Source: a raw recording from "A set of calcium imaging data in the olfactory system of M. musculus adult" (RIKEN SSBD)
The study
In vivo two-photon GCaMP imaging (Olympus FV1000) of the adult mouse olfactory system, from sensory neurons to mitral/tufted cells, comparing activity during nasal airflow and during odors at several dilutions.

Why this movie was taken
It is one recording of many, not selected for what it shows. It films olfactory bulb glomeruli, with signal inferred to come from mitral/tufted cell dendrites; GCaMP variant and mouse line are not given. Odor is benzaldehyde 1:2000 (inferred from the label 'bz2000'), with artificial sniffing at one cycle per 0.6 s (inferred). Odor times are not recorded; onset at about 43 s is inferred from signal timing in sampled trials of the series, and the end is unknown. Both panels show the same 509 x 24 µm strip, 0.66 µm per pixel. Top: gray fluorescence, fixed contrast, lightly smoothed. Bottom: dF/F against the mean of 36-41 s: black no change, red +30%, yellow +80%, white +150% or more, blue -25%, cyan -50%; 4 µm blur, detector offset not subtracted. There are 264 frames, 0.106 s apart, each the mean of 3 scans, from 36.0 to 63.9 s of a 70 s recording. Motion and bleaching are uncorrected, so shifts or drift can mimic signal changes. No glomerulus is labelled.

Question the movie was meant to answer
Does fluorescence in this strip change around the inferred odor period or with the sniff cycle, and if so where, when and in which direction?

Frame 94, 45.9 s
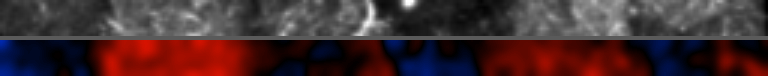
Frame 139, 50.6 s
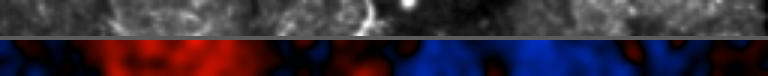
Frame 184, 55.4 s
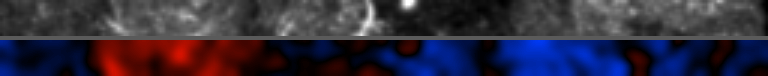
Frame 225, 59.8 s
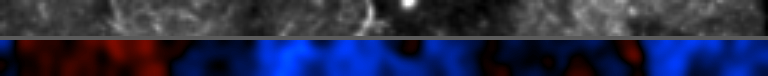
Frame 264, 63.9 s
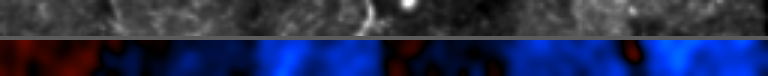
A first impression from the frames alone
One glomerulus moves earlier in the sniff cycle during the odor and stays shifted after the excitation ends. In the notes' measurements this patch leads the end patch by about 0.03 s before the odor but by about 0.1 s late in the odor and still by about 0.1 s at 63 s, while the end and broad patches keep their relative timing. A whole-field movement or a change in the sniff pump would shift all patches together. Odor-induced plasticity, stronger inhibition that cuts each response short, or loss of late-phase input are inferences. A rival is that the patch holds two subregions of different phase and the late-phase one faded; its half nearer the dim stretch does become relatively dimmer from about 49 s.

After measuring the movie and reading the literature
One glomerular patch peaks earlier after odor onset
In a single recording of a mouse olfactory bulb, one patch came to peak about 0.1 s earlier in each artificial sniff than its neighbour soon after an odor response began, in every sniff measured, and was still early eight seconds after the neighbours' odor excitation ended; the cause, and whether the odor had fully cleared, are untested.

What is missing comes first: this is one trial without a blank, a repeat, or recorded airflow and odor, so the timing change is seen but its cause is untested, and even its link to the odor rests on coincidence in time.

Before the odor, the tuft patch peaks about 29 ms before the end patch in each artificial sniff. At about 43.6 s tuft, end and broad patches are excited. For about three cycles the tuft patch runs later than end, then reverses. It leads by more than 60 ms in 0 of 11 sniffs before, 15 of 15 at 46-55 s and 13 of 13 at 56-63 s (neighbouring fits overlap). The lag settles near -115 ms with no return by the end of the clip.

Two things narrow the first reader's account. The shift is complete within about three seconds, not a slow drift. And the end patch is no fixed reference: both broad and mid fall about 30-45 ms further behind it, so it probably advances as well. The tuft change is the largest, not the only one. Its two halves also differ slightly.

The tuft shift fills its patch, with a step at the border and early pixels rising from 0.2% to 89-95%, which contradicts two spatially separate subregions changing weight. Averaging three scans, 8-bit coding and a slow trend do not create it. Lateral motion is negligible, but texture similarity falls in all patches, so a small axial movement is not excluded.

Rise, peak and trough all move, so inhibition that merely truncates responses is insufficient. I prefer loss of late-phase drive after its initial recruitment (inference, about 0.5). Against it, mean brightness at 56-60 s is only 4% down, and the end patch advances while still excited; a true advance is therefore open.

'After-effect' is not established. The dim stretch stays suppressed to about 60-61 s, so odor may linger, although its rhythm is nearly back by 62-64 s while tuft timing is not.

The nearest paper I opened, PMC7378796, reports mitral-cell advance of similar size during excitatory odors. What remains new is the persistence near baseline brightness, in one patch. The probable source paper could not be opened and may plot it.

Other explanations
1. True advance or an added early component. For: rise, peak and trough all move; end advances while excited. Against: printed advances accompany excitation, whereas the tuft is near or below baseline. About 0.27.
2. Residual odor holding the patch in its odor state (compatible with either mechanism; decides whether this is an after-effect). For: dim stretch stays suppressed to about 60-61 s; mid and left change at 57-58 s. Against: dim rhythm nearly recovered by 62-64 s (0.0068 vs 0.0076) with tuft timing unchanged. About 0.4 as contributor.
3. Spatial subregions of fixed phase with changing weight: 0.2% early pixels before, 89-95% after. 0.05. Mixtures within a pixel stay open and would be the cellular form of the preferred reading.
4. Inhibition only cutting responses short: rise and trough move too. 0.08.
5. Inhibition driven directly by the broad patch: its excitation ends at 55.4 s, shift persists. 0.04.
6. Imaging or processing artefact: lateral motion at most 0.13 µm; haze of the dim stretch 3-4 times too small; averaging and 8-bit simulation negative. Axial movement not excluded: texture correlation falls to 0.86 in tuft, 0.84 in end, 0.88 in broad, partly recovering. 0.06.
7. Pump or whole-field change: the four patches move by different amounts; airflow itself was not recorded. Small.

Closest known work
Nearest opened: PMC7378796 (passages): putative mitral cells fire earlier in the sniff during excitatory odors (268.6 to 206.7 ms after inhalation), putative tufted cells do not. Same: odor-linked advance of similar size. Left as new: an advance in a glomerular calcium signal near or below baseline brightness, still present about 8 s after neighbouring excitation ends, in one patch of one trial.
PMC8059884 (passages): adapting, suppressive and biphasic glutamate drive in glomeruli; no post-odor sniff phase in passages read.
PMC4672005 (passages): adaptation changes temporal profiles of mitral/tufted responses; no post-odor phase in passages read.
PMC6306510 (passages): faster inhalation or higher concentration shortens latency by 16-18 ms.
PMC6597857 (passages): inhalation-linked two-photon dynamics at 0.25 Hz.
PMC3610170, PMC3260228 (passages): sniff-linked dynamics; no post-offset phase shift in passages read.
Not opened: Patterson et al. 2013 ('odor afterimage') and Fukunaga et al. 2012, citations only.

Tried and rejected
- Absolute phase against a fixed clock: rejected; pump-frequency fits ranged 1.662-1.687 Hz, which accumulates to tens of ms; relative lags used.
- Windows over 43.5-45.5 s: not used for window phase because of the onset transient.
- First simulation used a trend containing residual rhythm: fixed phase gave +15/+24 ms and an inserted 90 ms advance came back as about 40-60 ms. Replaced by a spline-trend simulation, which returned 0 and -90 ms exactly, without noise.
- Projection, averaging, excerpting: simulating 3-scan averaging and 8-bit gamma coding returned -16 to -36 ms for a true -30 and -112 to -123 for a true -115; saturated tuft pixels about 1 in 100,000. Averaging over the 24 µm strip height does not make it, as pixels show it. The excerpt hides anything after 63.9 s, so recovery cannot be tested.
- Spatial mixture, lateral motion, background dropout: did not account for it.

